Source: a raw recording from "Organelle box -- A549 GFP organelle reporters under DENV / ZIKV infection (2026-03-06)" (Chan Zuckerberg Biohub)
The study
Live human lung adenocarcinoma cells (A549), each well carrying one GFP-tagged organelle marker, are imaged in 3D every 6 h on a spinning-disk confocal in two uninfected wells, a dengue-infected well and a Zika-infected well.

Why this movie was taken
It is one of 9 dengue fields (well C1) with the MAP4 marker, in a collection built to compare organelles across conditions; it was not chosen for what it shows. Left: GFP-MAP4, marking microtubules, as a maximum projection that may not span the cells' whole depth, reduced in size, gamma 0.7, brightest parts may saturate. Right: label-free phase reconstructed from brightfield, one plane. Scale 0.353 µm per pixel. Four frames, at 0, 6, 12 and 18 h after the first; filming began a few hours after virus was added, dose not given. No channel shows which cells are infected. Cells can move, divide or detach unseen between frames. Bleaching, drift and focus are uncorrected. Fields of one well may overlap and are not independent replicates.

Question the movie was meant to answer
Do the microtubule marker and the cells' shape, number or arrangement change over 18 h in a dengue-infected well, and does any change differ from uninfected wells?

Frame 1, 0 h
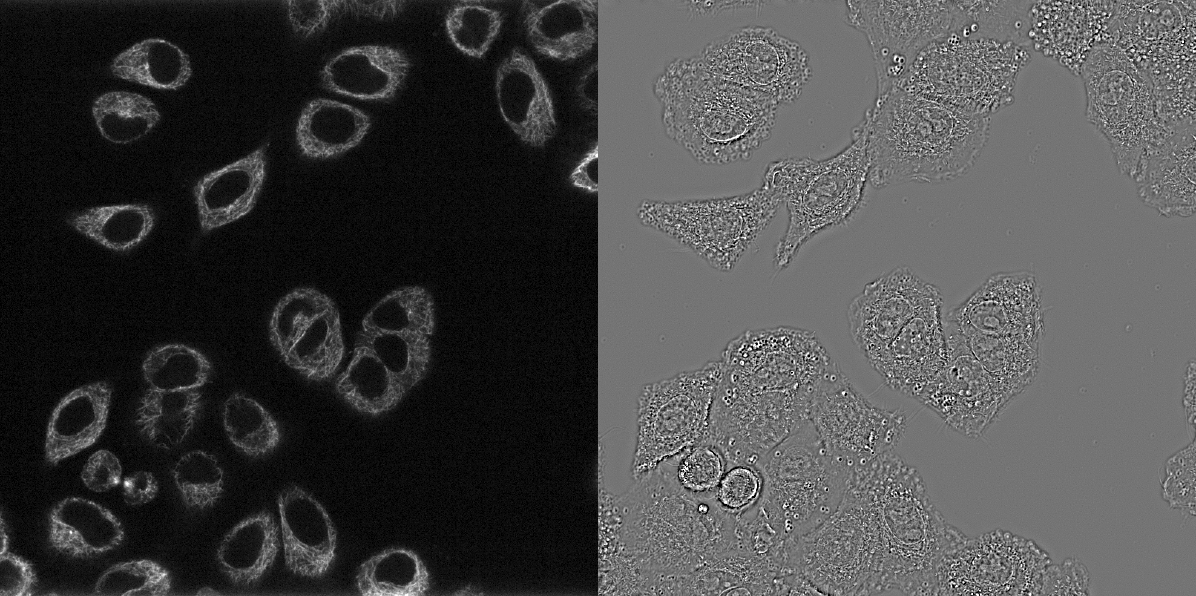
These A549 cells are epithelial-like lung carcinoma cells that grow as spread, touching islands and divide roughly once a day. Their microtubules position organelles, carry cargo and, in mitosis, are rebuilt into a spindle. MAP4 binds along the microtubule lattice and stabilises it, so GFP-MAP4 reports where polymer lies and how much MAP4 is bound, not microtubules alone. In other work, dengue replicates on remodelled perinuclear ER membranes, and the related Zika virus gathers microtubules into a cage around its replication sites, in A549 cells too (PMC11891074, PMC13288479). The experiment asks whether any such rearrangement, rounding or cell loss develops here.

A few hours after virus addition, the cells look like a healthy growing culture. Most keep a fine filament mesh around a MAP4-free nucleus. Phase shows broad, flat margins extending well beyond this mesh, so the projection probably misses the lowest microtubules. Two small round cells in the lower island are probably sisters finishing cytokinesis: two bright MAP4 foci about 4 µm apart face each other across a dim gap at their contact, as microtubule bundles do on either side of a midbody. In the central group, two nuclei lie close together with a dense MAP4 strip between them, either a binucleate cell or two tightly apposed or overlapping neighbours. Some nuclei are indented or flattened beside denser MAP4, notably in the upper-left pair. This is common around the centrosome and is also seen in uninfected wells at this time, so nothing here identifies infection.

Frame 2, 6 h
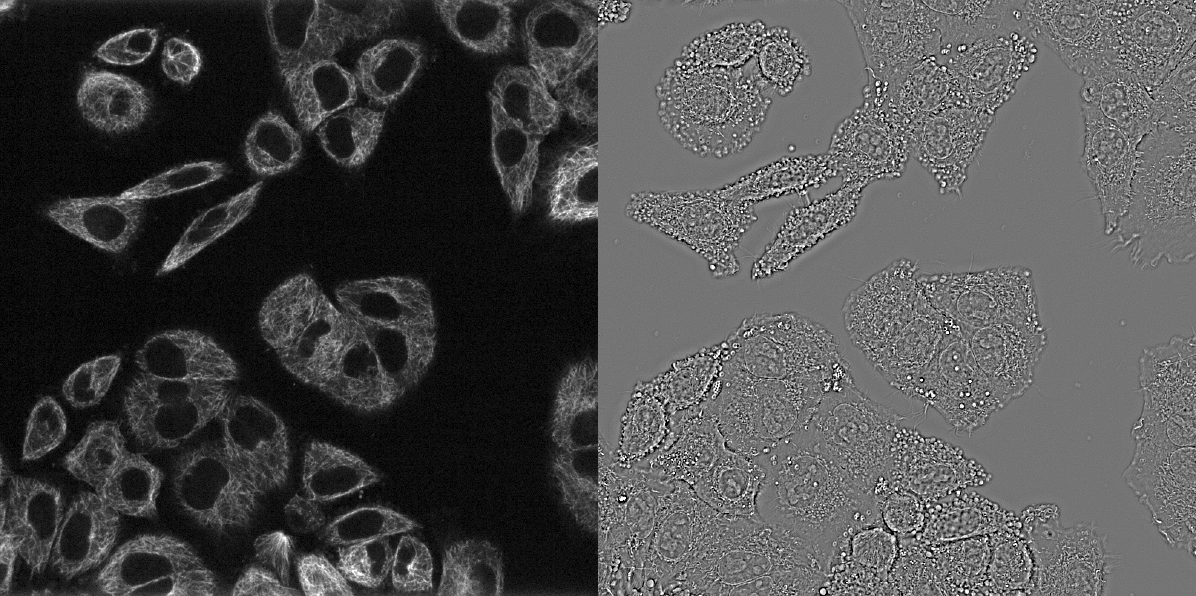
The culture keeps growing, with no general rounding or cell loss. More cells now carry MAP4 meshes around separate nuclei. The upper-left pair has become a trio, and two nuclei sit where one elongated cell lay at the upper right, so divisions probably occurred unseen, although migration also adds cells. The small round pair has been replaced by two adjacent, flatter cells with interphase meshes, supporting the reading of sisters that finished cytokinesis and respread. Farther along the lower island, two other rounded cells now touch. In one, MAP4 filaments fan out from a focus facing the contact; the other is dim and sparsely speckled. They may be sisters late in division, though the unequal MAP4 leaves this uncertain.

In the central group, the left cells now press against their neighbours, and MAP4 filaments fill much more of the flat cytoplasm. Across the field the mesh covers about half of the cell area, up from a third. Two uninfected fields rise just as sharply in the same 6 h, so this is not a dengue effect. Cells were already flat in phase at 0 h, so capture of lower planes probably contributes much of it, beside some spreading. The closely set nuclei there remain unresolved.

Several cells near the upper left are narrower, with filaments along their long axes, as in migrating or recently divided cells. No consistent perinuclear cage appears.

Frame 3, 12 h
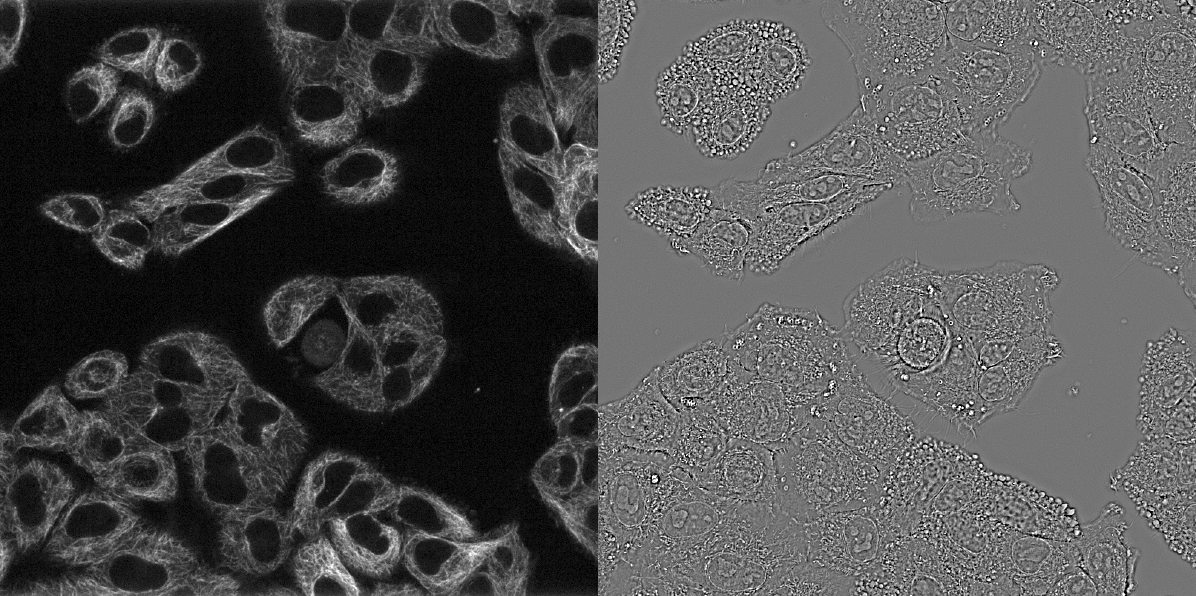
The culture keeps dividing and packing more tightly. In the upper-left trio, two smaller cells with interphase meshes replace the large round cell, and another small pair replaces the polygonal cell below, so both probably divided unseen. The elongated cells beside that pair now lie in a compact row of three, perhaps after a neighbour migrated in. In the lower island, meshed cells occupy the site of the two rounded cells, so that rounding was transient.

In the central group, one cell about 16 µm across has rounded up, and its MAP4 is dim and diffuse rather than filamentous. Mitotic entry is the likeliest reason: interphase microtubules disassemble, and mitotic phosphorylation reduces MAP4's ability to stabilise them (PMC5778756). No spindle is resolved, however. The projection may miss it in a tall cell, or this cell may be dying or detaching. A MAP4-poor zone surrounds it, where a mesh lay at 6 h, and the left neighbour's mesh now ends in a crescent. The rounding cell withdrawing its own cytoplasm probably opened this zone; fine fibres crossing the group's outer margin there resemble retraction fibres. The neighbour may also have pulled back.

The upper-left island and cells at the right edge have become strongly granular in phase, suggesting vesicles or lipid droplets. Elsewhere, meshes remain intact, with no widespread perinuclear cage or cell loss. Uninfected wells also contain rounded cells with dim, diffuse MAP4 and granular cells, so neither indicates dengue damage.

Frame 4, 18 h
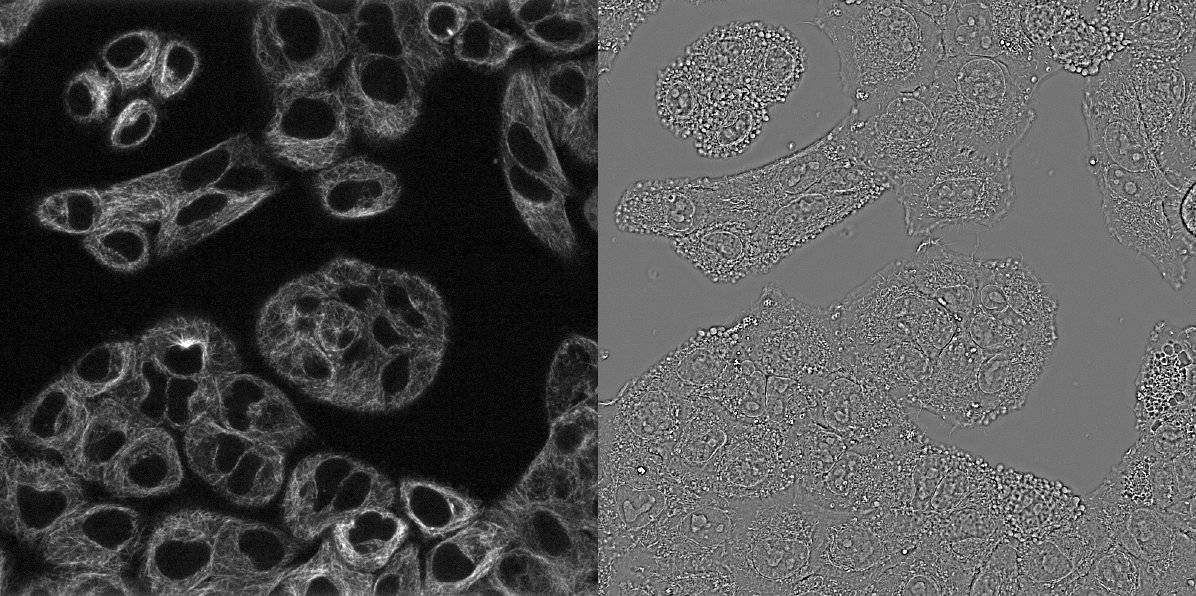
The culture keeps cycling and packing, and the central group has closed the MAP4-poor zone around its rounded cell. That filament-free state is gone, the crescent neighbour's mesh is continuous again, and more nuclei are packed into the group. Division and respreading therefore look likelier than the death or detachment considered at 12 h, though the division itself went unseen. Near the same place sits a rounded cell about 14 µm across, with filaments radiating from one focus. It is probably a daughter rebuilding its interphase array around its centrosome, but could be the same cell, undivided, with its microtubules regrown, or a cell overlapping its neighbours.

In the lower island, one cell has an intense MAP4 focus with radiating filaments beside its nucleus. Centrosomes nucleate more microtubules before mitosis, so this may be prophase. At the right edge, another cell has rounded with dim, diffuse MAP4, as the central one did.

At least two other right-edge cells, granular at 12 h, are now crowded with sharply outlined vacuoles, the largest about 4 µm across, and the MAP4 mesh in the upper one is sparse and broken by holes. Swollen endosomes or ER, or large lipid droplets, could produce this. An uninfected well also holds a cell with clear vacuoles excluded from its mesh at this time, so vacuolation alone does not show dengue. Nor do the indented nuclei, which were present at 0 h and occur in uninfected cells. Meshes persist without a widespread cage or obvious cell loss.

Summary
A549 cells use microtubules to support their shape and transport, then rebuild them to divide. MAP4 binds and stabilises these polymers, so its signal reflects both polymer and bound MAP4. At 0 h the cells formed loose islands with perinuclear meshes, and one small round pair was probably finishing cytokinesis. By 6 h filaments filled more of the flat cytoplasm, probably largely through a different captured depth, plus some spreading, and another rounded pair appeared in the lower island. The upper-left island went from two cells to three at 6 h and four at 12 h, and nuclei also increased in the central and lower groups, probably through unseen divisions plus some migration. At 12 h one central cell was round with dim, diffuse MAP4, probably mitotic. By 18 h that round state had resolved and the group held more nuclei in a continuous mesh. One lower-island cell had an intense juxtanuclear MAP4 focus, perhaps an active centrosome, and right-edge cells had filled with vacuoles. No widespread cage, collapse or cell loss developed.

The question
Cell number and packing rose: cells covered about 58% of the field at 0 h and 83% at 18 h. Three uninfected fields rose from 49 to 72%, 50 to 72% and 65 to 84%, so growth looks alike. The MAP4 mesh widened from a third to over half of the cell area, mostly by 6 h, and two of those uninfected fields did the same; in the third the captured slice thinned, showing how much depth matters. Rounded cells with dim MAP4, bright MAP4 foci, indented nuclei, granular cells and a vacuolated cell all occur in uninfected wells too. No change here is therefore clearly specific to dengue, and general microtubule breakdown is not supported. In other work, Zika forms microtubule cages in A549 cells, seen by 24 h after infection (PMC13288479), so the last frame may be early. Infected cells are unmarked and few fields were compared, so a subtle, rare or later effect remains possible.

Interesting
1. The upper-left island doubled from two cells to four by 12 h while its area stayed near 2,000 µm², and it was strongly granular in phase by 12 h, unchanged at 18 h. Right-edge cells went further, from granular at 12 h to vacuole-filled at 18 h. The island may be a compact clone, and these cells may be accumulating vesicles, lipid droplets or swollen endosomes or ER. Confidence is high for the pattern and low for the cause, since uninfected wells contain granular cells and a vacuolated one. Lipid, endosome, ER and viral-antigen staining, with counts in every well, would help.

2. A rounded cell with radiating filaments at 18 h, about 14 µm across, lies near the place of the 12 h rounded cell, about 16 µm across. A daughter rebuilding its array is likeliest, but return to interphase without division, overlap or a cell-in-cell event (entosis) is possible. Confidence is low. Frequent 3D imaging with membrane and DNA markers would distinguish them.

3. Several nuclei are indented beside dense MAP4 from 0 h onward, and in uninfected wells too. Microtubules gathered at the centrosome may press on the nucleus, or nuclei may be lobed after imperfect division. Confidence is moderate for the association, low for causation, and there is no sign that dengue causes it. Centrosome and lamin labels, and brief nocodazole treatment, would test it.

